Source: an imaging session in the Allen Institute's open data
# In motor cortex, the response to water varies with where the spout stops

A mouse spent a quarter of an hour pulling a water spout towards its mouth with the activity of one neuron. It did not get better at this, and the neuron ended the session less active than it began. The surrounding cells, however, followed the events at the mouth in surprising detail.

Often the spout overshot and stopped about 0.7 mm closer than it needed to. One cell fired after all 18 rewards delivered at this nearer position and stayed almost silent after the other 11, although it also fired on some failed trials. A second cell showed a similar preference. Seven more cells fell quiet with the water and remained so until the spout was taken away. Some of what looks like a reward signal in this patch of motor cortex is probably a signal about the body and an object within its reach.

## The circuit and the experiment

The cells lie 125 µm deep in primary motor cortex, in the upper part of layer 2/3. Excitatory neurons of this layer combine input from sensory cortex and thalamus, excite one another, and drive the deeper neurons that carry commands out of the cortex. In this nine-month-old male they made the calcium indicator GCaMP6s, which brightens when a cell fires. Twenty-one cells chosen by the experimenter were imaged about 19 times a second, for five minutes at rest and then for 14.5 minutes of the task.

One of them, the conditioned cell, controlled the spout. Each trial waited for this cell to be quiet, then began with the spout withdrawing and, 0.2 s later, a tone. Whenever the cell's brightness exceeded a threshold, the spout advanced in steps of 0.685 mm, faster for a brighter cell. Nine steps within ten seconds brought it into position, and the next lick released water. The mouse succeeded on 29 of 61 completed trials. Its earlier practice is not recorded. In the published version of the task, a pole on the spout lets the whiskers feel its position (Daie and colleagues, 2026 preprint, PMC12991118).

Responses below are percentage rises in fluorescence over a cell's baseline. An "event" is a rise of roughly 45% or more within 0.4 s, which probably reflects a burst of spikes. Times relative to behaviour could share an error of up to 0.3 s, which would not change the order of the cells.

## Three groups take turns around each reward

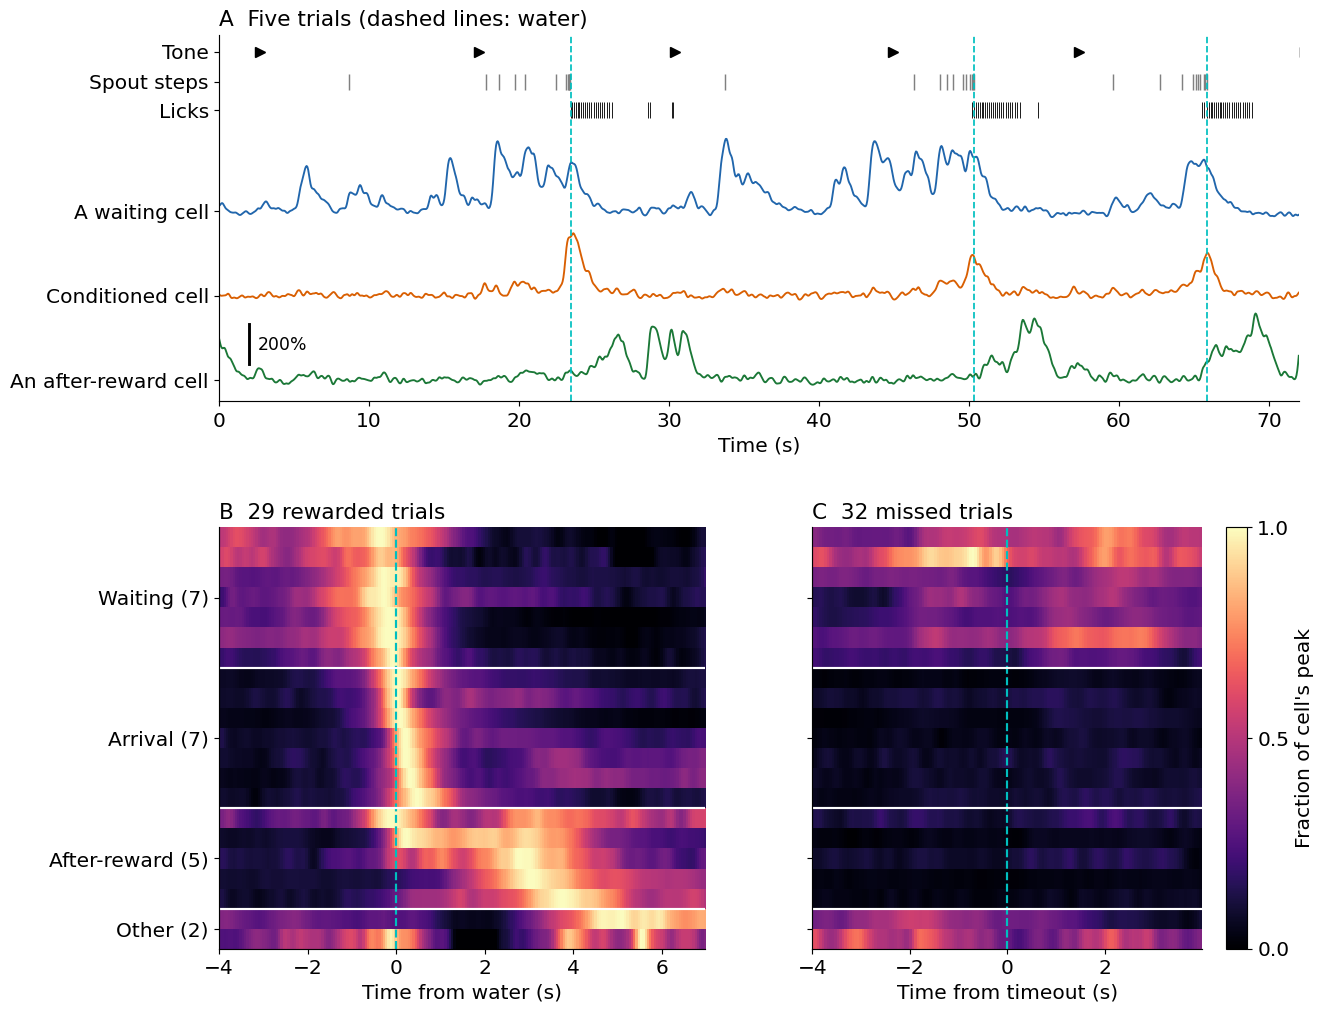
All 21 cells changed their activity around the reward more than around randomly shifted times (each p < 0.01). Because they were hand-picked, this says little about the cortex at large. Grouped by which ones rose and fell together, 19 of them formed three sets.

Seven **waiting cells** fired irregularly while the spout was out of reach, on successful and failed trials alike. On successful trials they peaked 0.1 to 0.4 s before the water. Seven **arrival cells**, including the conditioned cell, peaked within the half second after the rewarded lick. Five **after-reward cells** reached their joint peak 3.1 s after the water, although two of them were brightest at the reward itself. The order was reliable: peak times on alternate rewards agreed with a rank correlation of 0.91.

The after-reward cells were the most selective. They produced 13.7 events per cell per minute from one to six seconds after water, against fewer than 0.5 during missed trials. The strongest of them rose by about 200% or more after every reward. On 23 of the 29 it peaked after the main bout of licking had ended, so it does not simply follow the tongue's rhythm. Nor does it need water. It reached about 300% on one miss, when the mouse licked a dry spout nine times, and about 150% on two misses with no recorded lick.

A likely explanation is that the groups accompany successive actions: getting ready, meeting the spout, and whatever mouth or paw movements finish a drink. The conditioned cell peaks at reward by design, since it causes the reward. The others presumably share its inputs or respond to the spout's approach.

## Two cells distinguish stops less than a millimetre apart

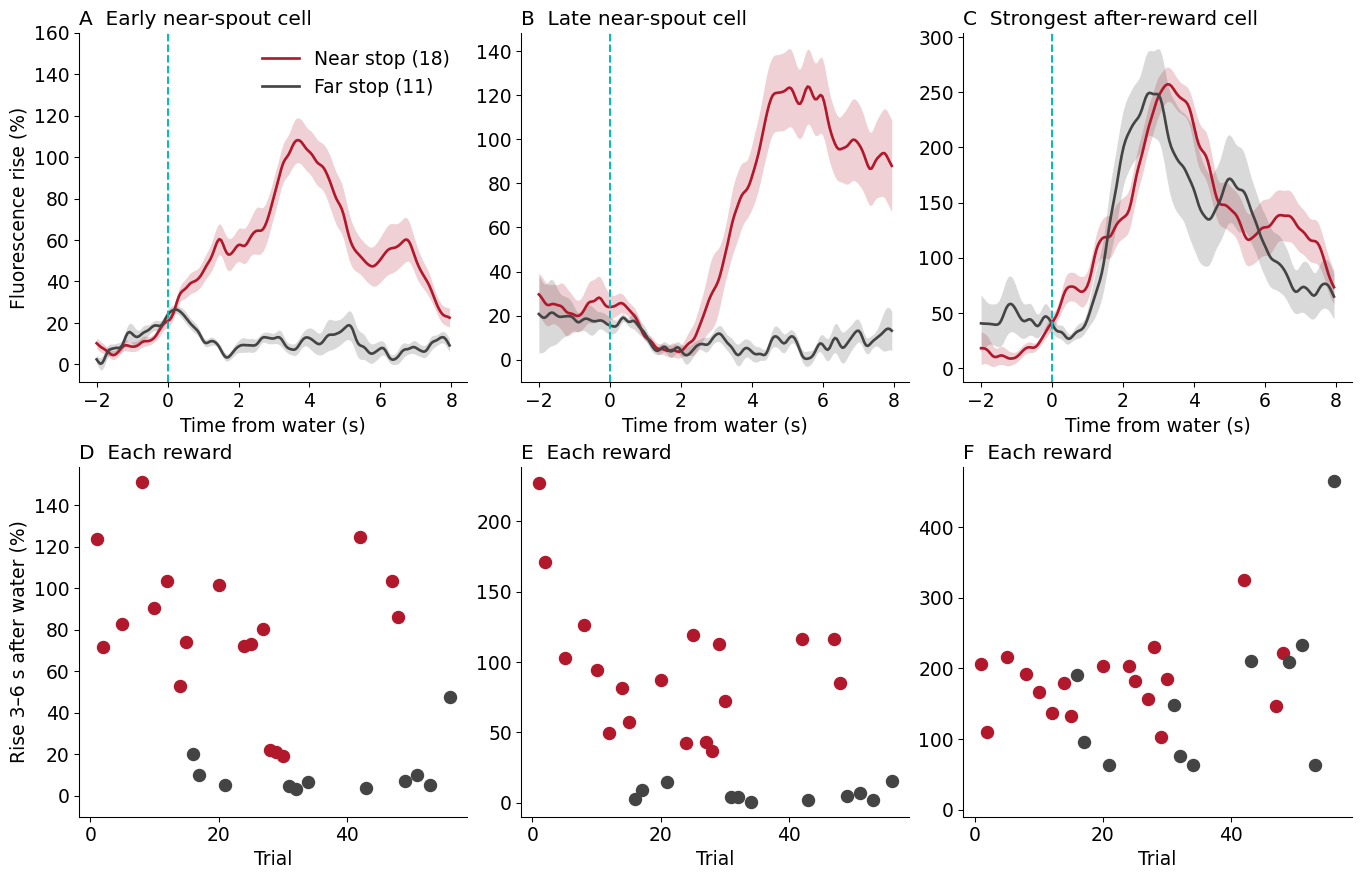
The spout kept stepping until the rewarded lick. On 18 rewards it took at least one step beyond the required nine and stopped 0.7 to 0.8 mm closer. On 11 it stopped at nine. The water valve opened for the same time in both cases. These positions are inferred from the motor's commands, and the comparison was prompted by the responses themselves.

Two cells differed sharply between the stops. The early one, a member of the after-reward group, began rising during drinking and peaked near 3.7 s. From three to six seconds after water it averaged 81% at near stops and 11% at far stops, though it barely responded at three near stops. The late one, which belonged to none of the groups, rose as drinking ended and peaked near 5 s. It averaged 97% against 6%, and its weakest near response (37%) was more than twice its strongest far response (16%). Both differences survive correction for testing all 21 cells (p < 0.001).

No other cell showed a reliable difference in that period. The strongest after-reward cell, for example, gave 183% and 165%. The population identified the stop on 28 of 29 held-out rewards, but fell to chance without these two cells. Earlier, during drinking, one arrival cell showed the opposite preference, with 70% at far stops and 16% at near ones.

The two kinds of reward already differed before the spout stopped. Near stops were commoner early in the session and followed conditioned-cell peaks twice as large, with fewer premature licks (0.8 against 3.5). Activity in the last second before water foretold the stop on about 26 of 29 rewards. Near stops also drew more licks afterwards (25 against 19).

None of the measured differences accounts for the split, however. The two cells switched off and on again as the stops alternated, and still responded to near stops after trial 40. Among rewards with similar lick counts, the late cell still gave 96% against 8% and the early cell 77% against 7%. Allowing at once for trial number, licking, burst size, time since the last reward and brain motion left partial correlations with the stop of 0.54 and 0.60.

The late cell is nevertheless no distance gauge. It also fired strongly during eight missed trials, seven of them in two runs of failures, with the spout short of its goal. It more probably accompanies an action that a close spout reliably provokes and that also occurs at other times. Wiping the face or touching the spout with a paw would fit, but that is a guess. For the early cell, which stayed quiet through the misses, contact with the lips or whiskers or a shorter tongue stroke would be candidates. Averaging all rewards together would have disguised both responses as unreliable reward coding.

## Waiting cells stay silent until the spout leaves

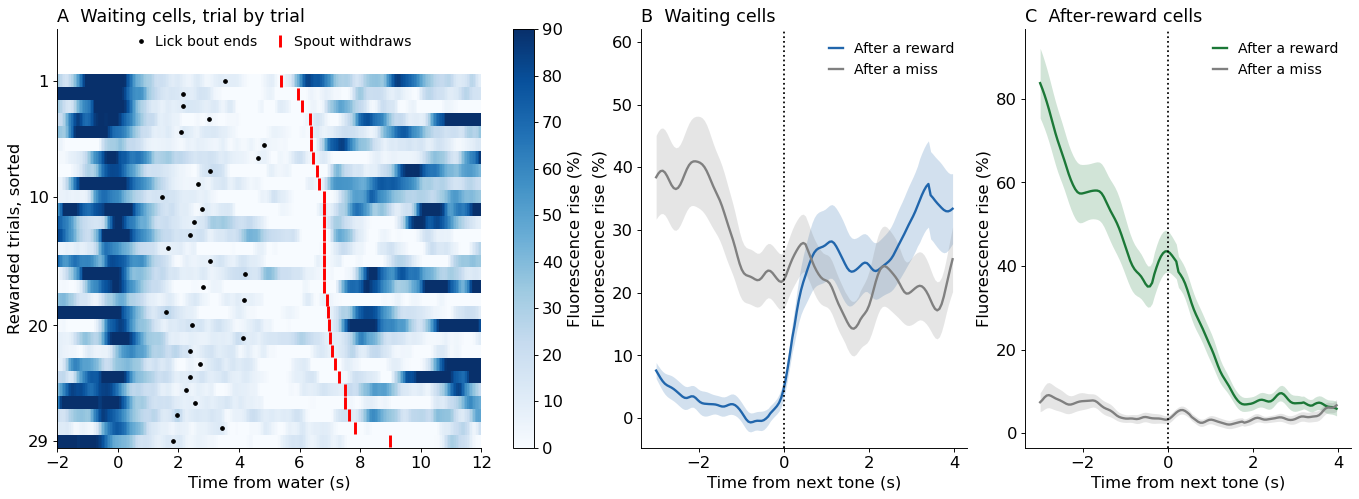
The waiting cells produced 6.9 events per cell per minute during missed trials, and 14.2 in the two seconds around a successful arrival. From one to six seconds after water the rate fell below one: about ten events from all seven cells across the 29 rewards. Cells picked for this drop on half the trials showed at least a fivefold drop on the other half.

Licking does not explain the length of the silence. The mouse licked about seven times a second in a bout that typically ended 2.5 s after the water. The spout stayed in place for a median of 6.8 s. Between the end of the bout and the withdrawal, the waiting cells still produced fewer than one event per minute each. In the two seconds after withdrawal they produced 10.0.

The interval to withdrawal varied from 5.4 to 9.0 s, and the group's first event moved with it (rank correlation 0.54, p = 0.002). It did not move with the end of licking (−0.07). The link was loose: the first event came within a second after withdrawal on 15 rewards, earlier on seven and later on seven. The end of a missed trial brought no such silence, and the cells carried on at 9.9 events per minute.

These cells therefore behave as if they belonged to an active state, perhaps of searching, which ends when the spout is at the mouth and resumes when it goes. They could drive or sense movements of the whiskers or forelimbs. Their silence could come from lost excitation, or from inhibitory neurons recruited by the after-reward cells.

## The last trial shapes the next response but not the next outcome

After a reward, the waiting cells rose by 28 percentage points as the spout withdrew and the tone sounded (panels B and C above). After a miss they were usually already active and rose by less than one point. Even after the 12 misses that left them quiet, they rose by only about five, so the tone alone does little. They may be resuming a search, or sensing the withdrawal itself, which spanned 6 to 7 mm after a reward but about 2 mm after a miss. Meanwhile the after-reward cells were still at 33% during the first second of a trial that followed a reward, against 4% following a miss.

About a second before the tone, the population revealed the previous outcome on 95% of held-out trials, fading to 76% in the second second after it. This need not be a memory, since the spout's position, the mouse's posture and the slow decay of the indicator all carry the past forward. It also had no detectable effect on performance. The same pre-tone activity predicted the coming outcome on only 53% of trials, and the mouse succeeded on 14 of 29 trials after a reward and 14 of 31 after a miss.

One effect may last longer. At near stops, the early near-spout cell gave 96% when the previous trial had been a miss and 53% when it had been rewarded. Its response grew with the time since the last water (rank correlation 0.77 over 17 rewards, or 0.57 without one run of three weak responses), while the late cell's did not (0.10). Adaptation that recovers over tens of seconds would produce this, as would a mouse that drinks more vigorously after a wait.

## The conditioned cell faded while the task got easier

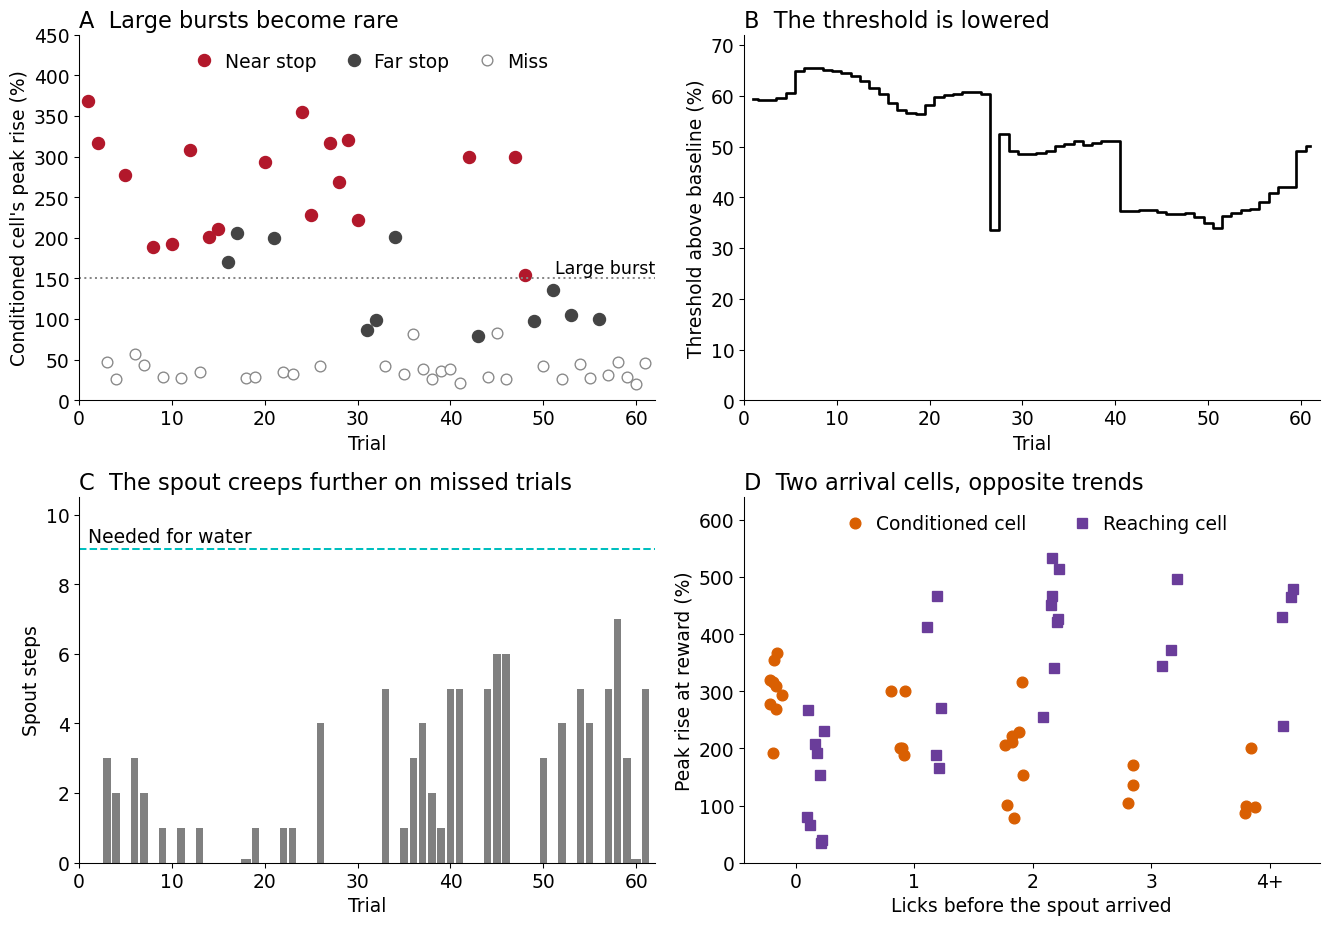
In the published work, mice typically improve within tens of trials, and the conditioned cell's response roughly doubles by trial 40. That did not happen here. The mouse won 11 of the first 20 trials, 10 of the next 20 and 8 of the last 21. It had one good run, nine successes in eleven trials near the middle, but successful trials became no faster overall.

The conditioned cell produced 19 large bursts, exceeding 150%, in the first half of the session and four in the second. They became rarer but hardly smaller, averaging 256% and 239%. Its peak at reward fell from 243% over the first ten rewards to 157% over the last ten, because six of those were won without a large burst. A failing image is an unlikely cause. The cell's baseline brightness held within about 7%, and some other arrival cells responded more strongly at the end than at the start.

The success rate hides part of this decline, because the threshold was lowered. It stood about 61% above baseline in the first 25 trials and about 38% in the last 21. Noise in a single image was about 21%, so the lower threshold let noise and very small fluctuations move the spout. Missed trials yielded 1.7 steps on average in the first 30 trials and 4.5 in the last 21, although the cell's mean activity on those misses hardly changed (4% and 5%).

One guess is that this weakened the lesson on offer, because the spout now advanced with little help from the cell. But the bursts had begun to fail before the main threshold change, and the waiting cells' rate on misses also fell by almost half, so falling motivation is at least as plausible. The session was also short, and one failure to learn does not contradict the published average.

Bursts began at about 1 per minute when the spout had taken at most one step, 4 per minute after two to four steps, and 7 per minute beyond that. A cell excited by the approach it causes would complete trials through positive feedback. But this rests on only 21 bursts, and since the cell itself makes the steps, a slow build-up within the cortex would look the same.

## Another arrival cell fires most when the tongue goes out early

When the spout crept in, the mouse often touched it with its tongue before water was available. One arrival cell, the "reaching cell" of panel D, followed this closely. It peaked at 140% on the nine rewards with no early lick and at 414% on the 15 with two or more. The rank correlation with early licks was 0.70, and remained 0.65 after allowing for time in the session.

Its two largest responses after a timeout, about 400% and 500%, came on two of the three missed trials in which the mouse licked a spout that had stopped short. During ordinary drinking it fell quiet, although the tongue was at its busiest. The cell therefore needs no water and does not count licks. It may take part in stretching for a distant target, though anticipation of water would also fit.

The conditioned cell showed the opposite trend, 299% without early licks and 161% with two or more. That follows from the apparatus, since a large burst brings the spout too quickly for early licks. Two cells that look alike on average thus dominate different kinds of arrival. Through the spout, one neuron's burst probably changes what the mouse and the circuit do next.

## At rest, the waiting cells still fire together

Before the task, the circuit was much sparser. Cells averaged 2.0 events per minute, against 4.9 during the task. The median cell spent 1.3% of its time more than 50% above baseline, against 9.7%. The after-reward cells were the quietest, at 0.6 events per minute. The conditioned cell already produced six large bursts, all within one minute, the biggest about as large as any it made for water.

The waiting cells remained the most active, at 3.8 events per minute, so they do not need the task. A single 48-second stretch held 64 of their 134 resting events. Their mean pairwise correlation was 0.35 at rest, compared with 0.23 for random sets of seven cells (p < 0.001) and 0.42 in the task. Outside that stretch the margin over random sets halved. This grouping therefore existed before the day's first trial, perhaps through shared input during spontaneous movement or arousal. The other two groups stood out only once the task recruited them: the correlation among after-reward cells rose from 0.28 to 0.56, while their correlation with waiting cells fell from 0.18 to 0.02.

## How far the evidence goes

These are 21 selected cells in one mouse, with no measurement of its paws, whiskers or pupil. Every proposed movement is an inference. Light from surrounding nerve fibres was not subtracted and probably inflates the correlations, especially the shared peak at reward. It cannot readily make one cell fall silent while another brightens, or give cells opposite preferences for the spout's stop.

Brain motion accounted for a median 16% of the second-to-second variance in activity. Removing that component left the reward responses at about 89% of their size and preserved the near-stop preference.

The protocol also scheduled about 2.5 s of blue photostimulation light after each trial, and the records do not say whether it was switched on. It would have begun 2.25 s after water, overlapping the late responses. However, it was scheduled after misses and far stops as well, so light alone cannot explain the differences.

Other work has found reward responses in motor cortex, including pyramidal cell responses that fade as the reward becomes familiar (eLife, 2022, PMC8856656). This session suggests a check on such signals. With the water held constant, two cells' responses went with a sub-millimetre difference in where it was served. Setting the spout's final position at random while tracking the face and paws would show whether that link is causal, and what those cells are following.

